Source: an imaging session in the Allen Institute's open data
# Hushed by the flashes, yet tuned to the picture: fast and slow VIP cells in mouse visual cortex

Eight familiar photographs were flashed at a mouse for an hour, and almost none of the VIP interneurons recorded in its visual cortex answered the repeated flashes with a burst. Most grew quieter at each flash and began to recover in the blank that followed. Such cells might seem to know nothing about what is on the screen. Yet four in five held a level of activity that depended on which picture was being repeated.

One picture did something stranger. When it came on, the VIP cells nearest the surface of primary visual cortex at first barely stirred. Then, flash after flash, they swelled together for about nine seconds. Cells 150 to 220 µm beneath them had, on average, made half their adjustment in about one second. The same order, deep first and shallow later, appeared in the average response to a missing flash. In this animal VIP cells look like a population held down by vision, whose members escape at different speeds.

## The cells and the experiment

VIP cells are inhibitory neurons named for the vasoactive intestinal peptide they make. Other work has shown that they chiefly inhibit somatostatin interneurons, which inhibit pyramidal cells, so VIP activity tends to take a brake off the cortex. Somatostatin cells inhibit VIP cells in return. Running usually excites VIP cells (Dipoppa and colleagues, Neuron, 2018), and high-contrast patterns suppress them (Millman and colleagues, eLife, 2020).

The mouse, a four-month-old male, was head-fixed on a running disc. A picture appeared for 250 ms every 750 ms, with grey in between. It repeated for a series of typically about 20 flashes and then changed, and licking at the change earned water. On 167 occasions a flash was omitted. The mouse knew the pictures from 15 earlier sessions but had met omissions in only one. Five minutes of grey screen came before and after the task, and a repeated 30-second film ended the session.

The mouse caught 55 of 64 changes in the first 36 minutes, though it often licked too early. After that it worked fitfully, catching 29 of 96, and the share of time it spent running rose from 20% to 59%.

Two-photon imaging followed the calcium indicator GCaMP6f about 11 times a second in primary visual cortex (V1) and the neighbouring lateromedial area (LM). Of 88 candidate cells, 17 were set aside as optical echoes from another depth, probable branches of other cells, or unusable signals. The remaining 71 form four groups: shallow V1 (11 cells, 79 µm below the surface), deep V1 (16 cells, 225 and 298 µm), shallow LM (20 cells, 75 and 150 µm) and deep LM (24 cells, 225 and 292 µm). "Deep" is relative, since all lie in the upper cortex. Activity is given as ΔF/F, the percentage rise in fluorescence above a cell's quiet level. It reads low in dim cells, like many in shallow LM.

## 1. The picture stream holds VIP cells down

Repeated flashes suppressed 56 of the 71 cells, including 38 of the 40 deep ones. Averaged over pictures, they excited none. Just one cell, in deep LM, was clearly excited by the flashes of one particular picture. Firing, as inferred from the calcium signal, fell within 300 ms of flash onset by 89% in deep V1 and 81% in deep LM, and by 51% and 63% in the shallow groups. It then climbed until the next flash. This sawtooth is the known behaviour of VIP cells with familiar pictures; new pictures excite them instead (Garrett and colleagues, eLife, 2020).

Half a second of grey was too short for full recovery. Fifty cells were less active during the task than during either long grey period, and only two were more active than in both. Locomotion does not explain this, because the mouse hardly ran during the first grey period.

A likely source of the suppression is somatostatin cells, which these familiar pictures are known to drive strongly (Najafi and colleagues, iScience, 2025). They were not recorded here.

## 2. Each picture sets its own level

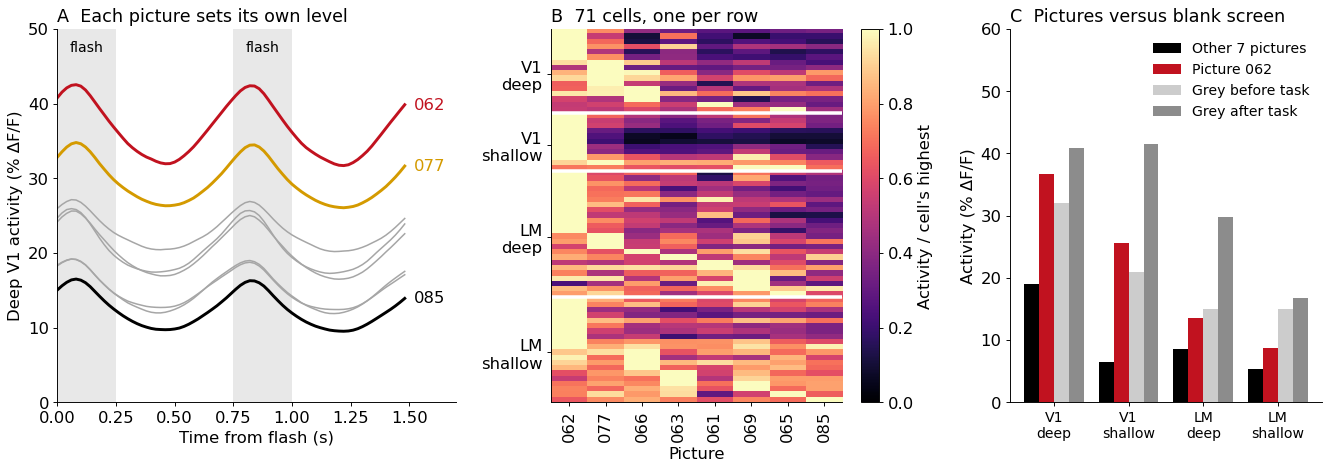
The sawtooth rode on a plateau whose height depended on the picture (panel A). Deep V1 averaged 37% ΔF/F during the picture catalogued as 062 and 12% during picture 085. The sawtooth itself swung only 7 points. In all, 56 cells distinguished among the pictures, and 57 did so once running, pupil size, licking and time in the session were allowed for. They included 25 of 27 cells in V1 and 31 of 44 in LM.

Preferences were lopsided (panel B). Picture 062 gave the highest activity in 37 cells, where an even split would give about nine. But the cells did more than rise and fall as one. Their pattern in the last quarter-second of a single grey gap identified the picture 55% of the time, in stretches of the session not used to learn the patterns. Chance is 12.5%. Running, pupil, gaze, licking and brain movement together scored near chance. Accuracy was much the same whether the mouse stood or ran (54% and 56%), and the other seven pictures remained distinguishable without 062.

Part of this signal is calcium left over from earlier cycles: inferred firing within the one gap gave 29%. The pattern also lagged the screen. In the first gap after a change it pointed to the old picture more often than the new, and it needed about six flashes to reach full accuracy.

The simplest account is that this tuning reflects how much each picture inhibits. Picture 062 brought both V1 groups to roughly their grey-screen level, above that of the first grey period and below that of the last, when the mouse was more aroused (panel C). One guess is that it offers little contrast in the part of the visual field these cells serve. Inhibition may not be the whole story: with their best picture, 8 of the 27 V1 cells exceeded their level in both grey periods, against 1 of 44 in LM. Some V1 cells may receive selective excitation or rebound after the flash.

## 3. One picture lets shallow cells swell for seconds

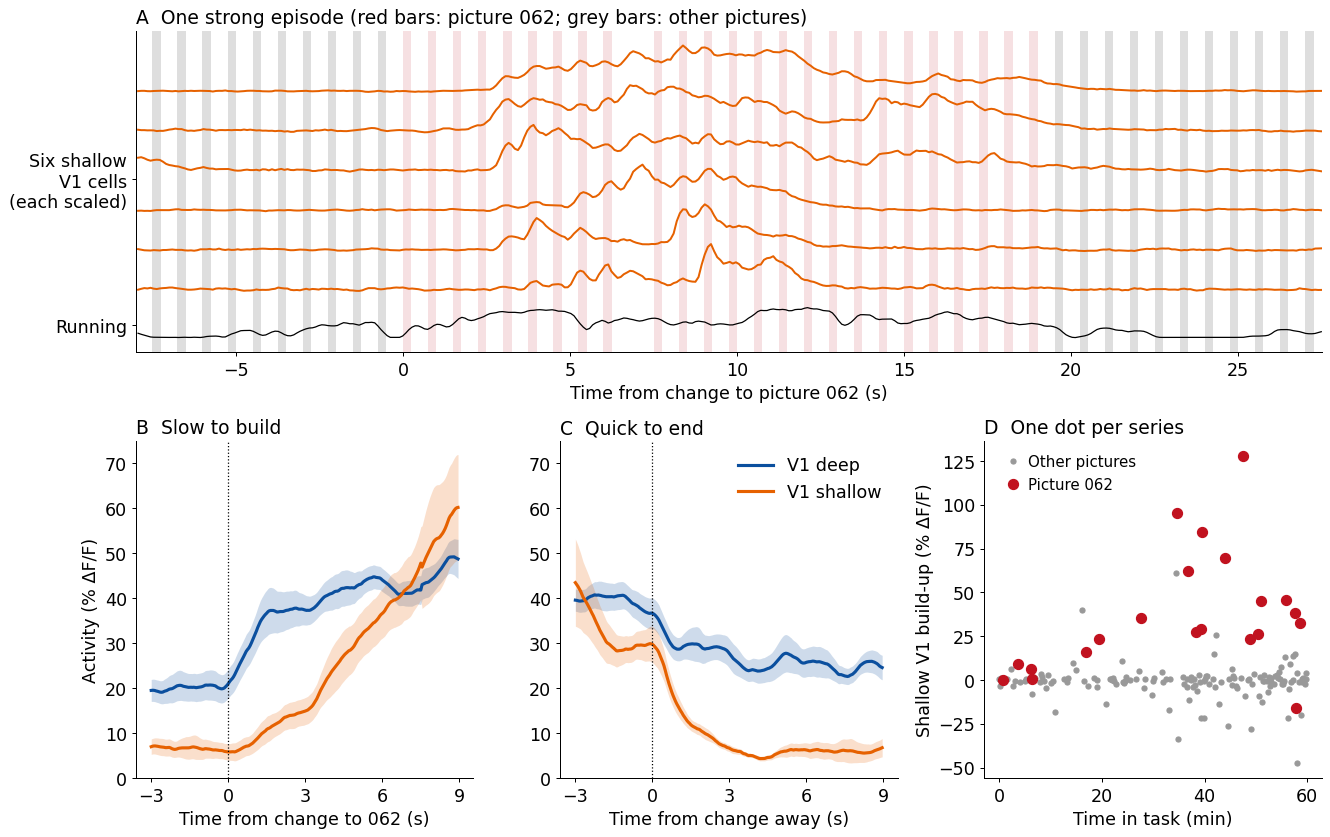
Shallow V1 cells were nearly silent for most of the task, averaging 6% ΔF/F with seven of the pictures. With picture 062 they climbed from 8% over the first two flashes to 45% over the eighth to twelfth. Activity rose in 20 of the 21 series of this picture, and all 11 cells took part to some degree, three of them most strongly. Series of the other pictures gave no average build-up, and none of 5,000 shuffles of the pictures matched the effect. Panel A shows the strongest episode, with cells joining at different moments.

The shallow group took 4.5 s to get halfway up (95% interval 3.7 to 5.8 s), against 1.1 s for deep V1 (panel B). Deep V1's pace varied, from under a second after the eight rewarded changes to 2.4 s after the 13 others, but it led in both cases. LM showed a weaker version of the same split. Among cells in both areas that rose appreciably, the 16 shallow ones needed a median of six flashes to get halfway and the 18 deep ones two and a half. The swell tended to crest near nine seconds and then sag. When the picture changed again, what remained halved in 0.9 s (panel C).

The quick fall argues against a merely sluggish indicator, and inferred firing built up too. The swell followed rewarded and unrewarded changes alike and needed no omission to start it. The surrounding tissue barely brightened.

The swell was almost absent in the four series of the first seven minutes and largest between about 35 and 50 minutes (panel D). It did not need running. Late in the session, picture 062 held these cells at 37% even when the mouse stood, against 7% with the other pictures. The level was higher during running, but not reliably.

One possible mechanism is a slow tipping of the mutual inhibition between VIP and somatostatin cells. If a picture drives somatostatin cells weakly, VIP cells gain a little in each gap, inhibit their rivals more, and gain further, until a stronger picture resets the contest. This is a hypothesis. A slowly fading inhibition left by the previous picture could look much the same.

## 4. When a flash is missing, cells recover in order

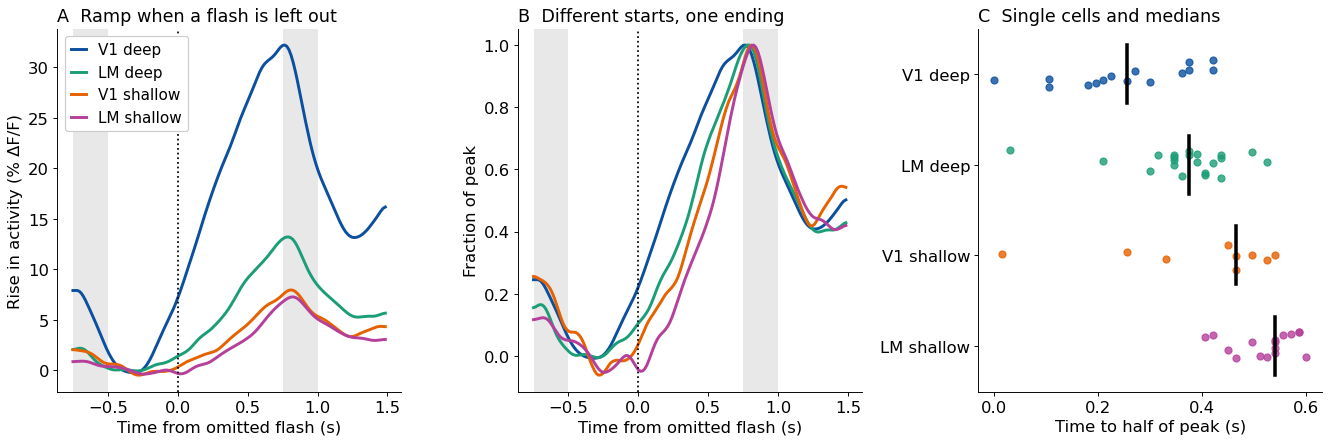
An omission stretches the grey gap from 0.5 to 1.25 s, and 61 of the 71 cells went on climbing through it. That ramp is well known. What stands out here is its order. Counting from when the flash was due, the median cell reached half its peak at 0.25 s in deep V1, 0.37 s in deep LM, 0.46 s in shallow V1 and 0.54 s in shallow LM (panel C). Being shallow added about 160 ms, and being in LM about 120 ms. The next flash (right-hand grey bar) cut all four groups off nearly together, with peaks within about 60 ms of each other (panel B).

Deep V1 came first whether the mouse stood or ran and in both halves of the session, and within each area deep cells preceded shallow ones. Response size did not account for this. The place of shallow V1 relative to the two LM groups was less secure.

Deep V1 also had the largest ramp, 32 points of ΔF/F against 13 in deep LM and 7 to 8 in the shallow groups (panel A). It rose on 96% of omissions, though four cells supplied about two-thirds of its size. A survey of many sessions found only slightly stronger omission responses at depth and no significant difference between layers or areas (Najafi and colleagues, 2025), so these differences in size may not be general.

The ramp gradually lost track of which picture was missing. Inferred firing identified it 29% of the time in ordinary gaps, 25% in the first quarter-second after the flash was due, and 14%, near chance, late in the omission.

The ramp is most simply read as continued recovery from the last flash, fastest in deep V1. It was already under way in the deep cells before the flash was due. Rebound or expectation may still contribute, because deep V1 overshot its average on the final grey screen (51% against 41%). With only one flash rhythm, recovery and expectation cannot be separated.

## 5. Over the hour, the ramp grows in LM but holds steady in deep V1

From the first half of the omissions to the second, the ramp more than doubled in LM: from 7 to 16 points in the deep cells and from 3 to 8 in the shallow ones. In deep V1 it held steady, at 32 and 29 points. Shallow V1 was similar in the two halves (6 and 7 points), but that hides an early rise: it had no ramp in the first ten minutes and 6 to 15 points in each ten minutes thereafter. Only deep V1 ramped strongly from the start.

The growth in LM survived allowance for running speed and pupil size. Deep LM did nearly all its growing in the first 36 minutes, while the mouse was performing well, and kept its ramp when performance fell.

Gradual satiety, a slow change in neuromodulation or adaptation of the inhibition itself might loosen the hold on the slower groups. The focus probably drifted too, but the ramp doubled even in LM cells whose resting brightness stayed steady.

## 6. Shallow V1 cells burst as a team

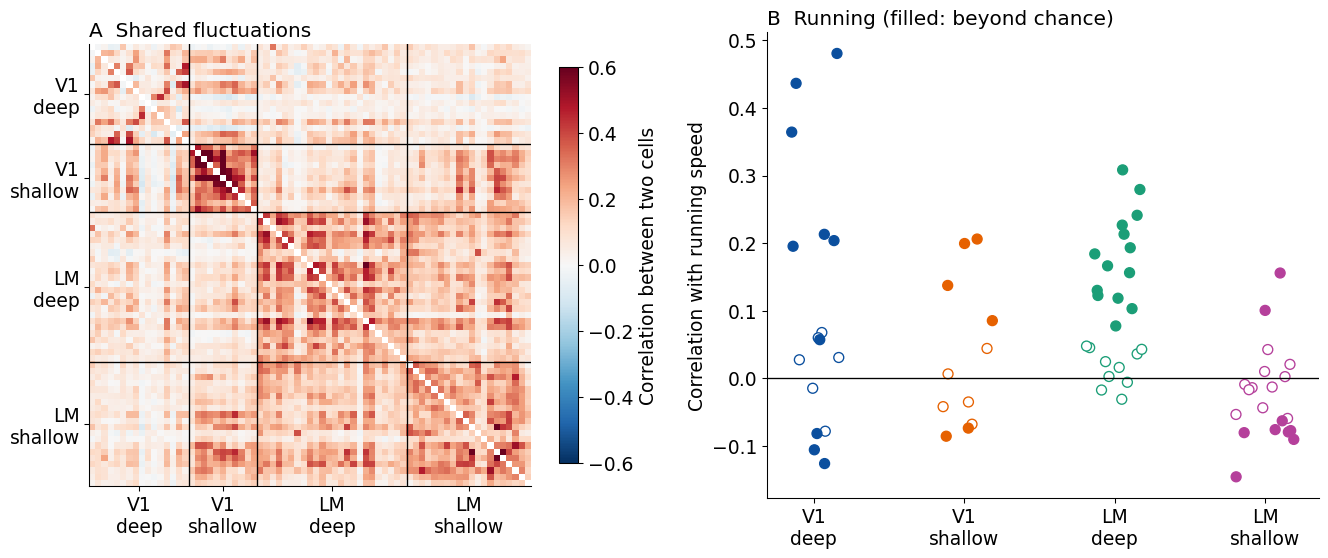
Cells fluctuated together from flash to flash beyond what the picture, running, pupil, licking and brain movement explained (panel A). The mean correlation was 0.18 for pairs in the same area and 0.09 for pairs across areas, against zero for time-shifted records. It remained 0.17 for same-area pairs imaged at different instants and depths, so leakage of light is an unlikely cause.

Shallow V1 cells were the tightest group, at 0.37, or 0.33 with picture 062 left out. Their lead came from rare joint bursts: without each group's most active 5% of moments they stood at 0.20, close to deep LM's 0.17. Deep V1 cells were the most individual, at 0.11. Shallow V1 cells shared more with shallow cells in LM (0.15) than with deep cells directly beneath them (0.09). LM was more of a unit: the sizes of its deep and shallow omission ramps correlated at 0.65 from one omission to the next, against 0.20 in V1.

Known anatomy offers a possible explanation. Multipolar VIP cells tend to lie near the border with layer 1 and bipolar ones deeper, and excitatory synapses onto the multipolar type strengthen more with rapid repeated use (Stachniak and colleagues, Journal of Neuroscience, 2021). Shallow cells sharing an input that runs through layer 1, and needing sustained drive to respond, would be both correlated and late. The subtypes of the cells recorded here are unknown, and that synaptic strengthening was measured over far shorter times than the swell.

## 7. Running divides the cells, and reward moves few

VIP cells are often described as broadcasters of locomotion and reward. During this task they were a divided audience. With picture and time in the session allowed for, 27 cells increased with running and 12 weakly decreased (panel B above). Deep LM was the most consistent, with 14 of 24 cells rising and none falling. In shallow LM two rose and seven fell. In deep V1 the picture predicted about 10% of the average cell's flash-to-flash variation, and running and pupil together 5%. In deep LM the ranking reversed, at 3% and 5%.

Arousal acted more uniformly once the pictures stopped. During the task 37 cells rose with pupil size and 18 fell, mostly weakly. On the final grey screen 45 rose and none fell, with median correlations of 0.2 to 0.4 in the four groups. This fits the idea that visual inhibition masks an arousal drive. Against it, only 22 cells followed the pupil on the first grey screen, when the mouse was mostly still.

After earned water, activity rose in 7 cells and fell in 13, leaving the population mean unchanged. The falls were about as large after changes the mouse missed, so they probably reflect the new picture. The rises were absent after misses, but could reflect licking or slowing down as well as water. By contrast, in an auditory task 83% of responsive VIP cells across the cortex responded to reward (Szadai and colleagues, eLife, 2022). Continued suppression by the flashes could have hidden such a signal here.

## 8. Almost no cell is indifferent, and one breaks the rule

Only one cell, in shallow LM, showed no reliable relation to flashes, picture identity, omissions or the film.

The film evoked a repeatable time course in 36 of 40 deep cells and 13 of 31 shallow ones. Dimness may explain much of that gap: among the brighter half of the cells, all 7 shallow ones and 26 of 28 deep ones followed the film. Shallow V1 was strongly active during the first showing (49% ΔF/F) and almost silent during the second (4%), although the mouse ran equally fast in both. Deep LM fell similarly, and deep V1 more gradually. The change of scene, or a slow decline from the preceding grey screen, could each explain this single event.

One deep V1 cell went against its neighbours. It fired mainly in the gaps, as they did, but it was the only cell whose activity fell during omissions. It was also one of the two cells more active in the task than on either grey screen, and it followed running more closely than any other (correlation 0.48). It behaves as though each flash triggers a brief rebound, so that a missing flash leaves it with nothing to rebound from.

## What this suggests about the circuit

In this mouse, familiar pictures governed VIP cells mostly by restraining them, and the activity that remained carried information about the picture. Deep V1 cells recovered furthest within each gap and were the most individual. Shallow cells needed a longer pause, or several seconds of a permissive picture, and then rose together.

If these cells inhibit somatostatin cells as VIP cells do elsewhere, the cortex would have two speeds of disinhibition: one renewed before every flash, and one that opens only after suppression has stayed weak for a while. That consequence was not measured. The evidence comes from one session, and the slow swell rests mainly on one picture and eleven cells at a single depth.

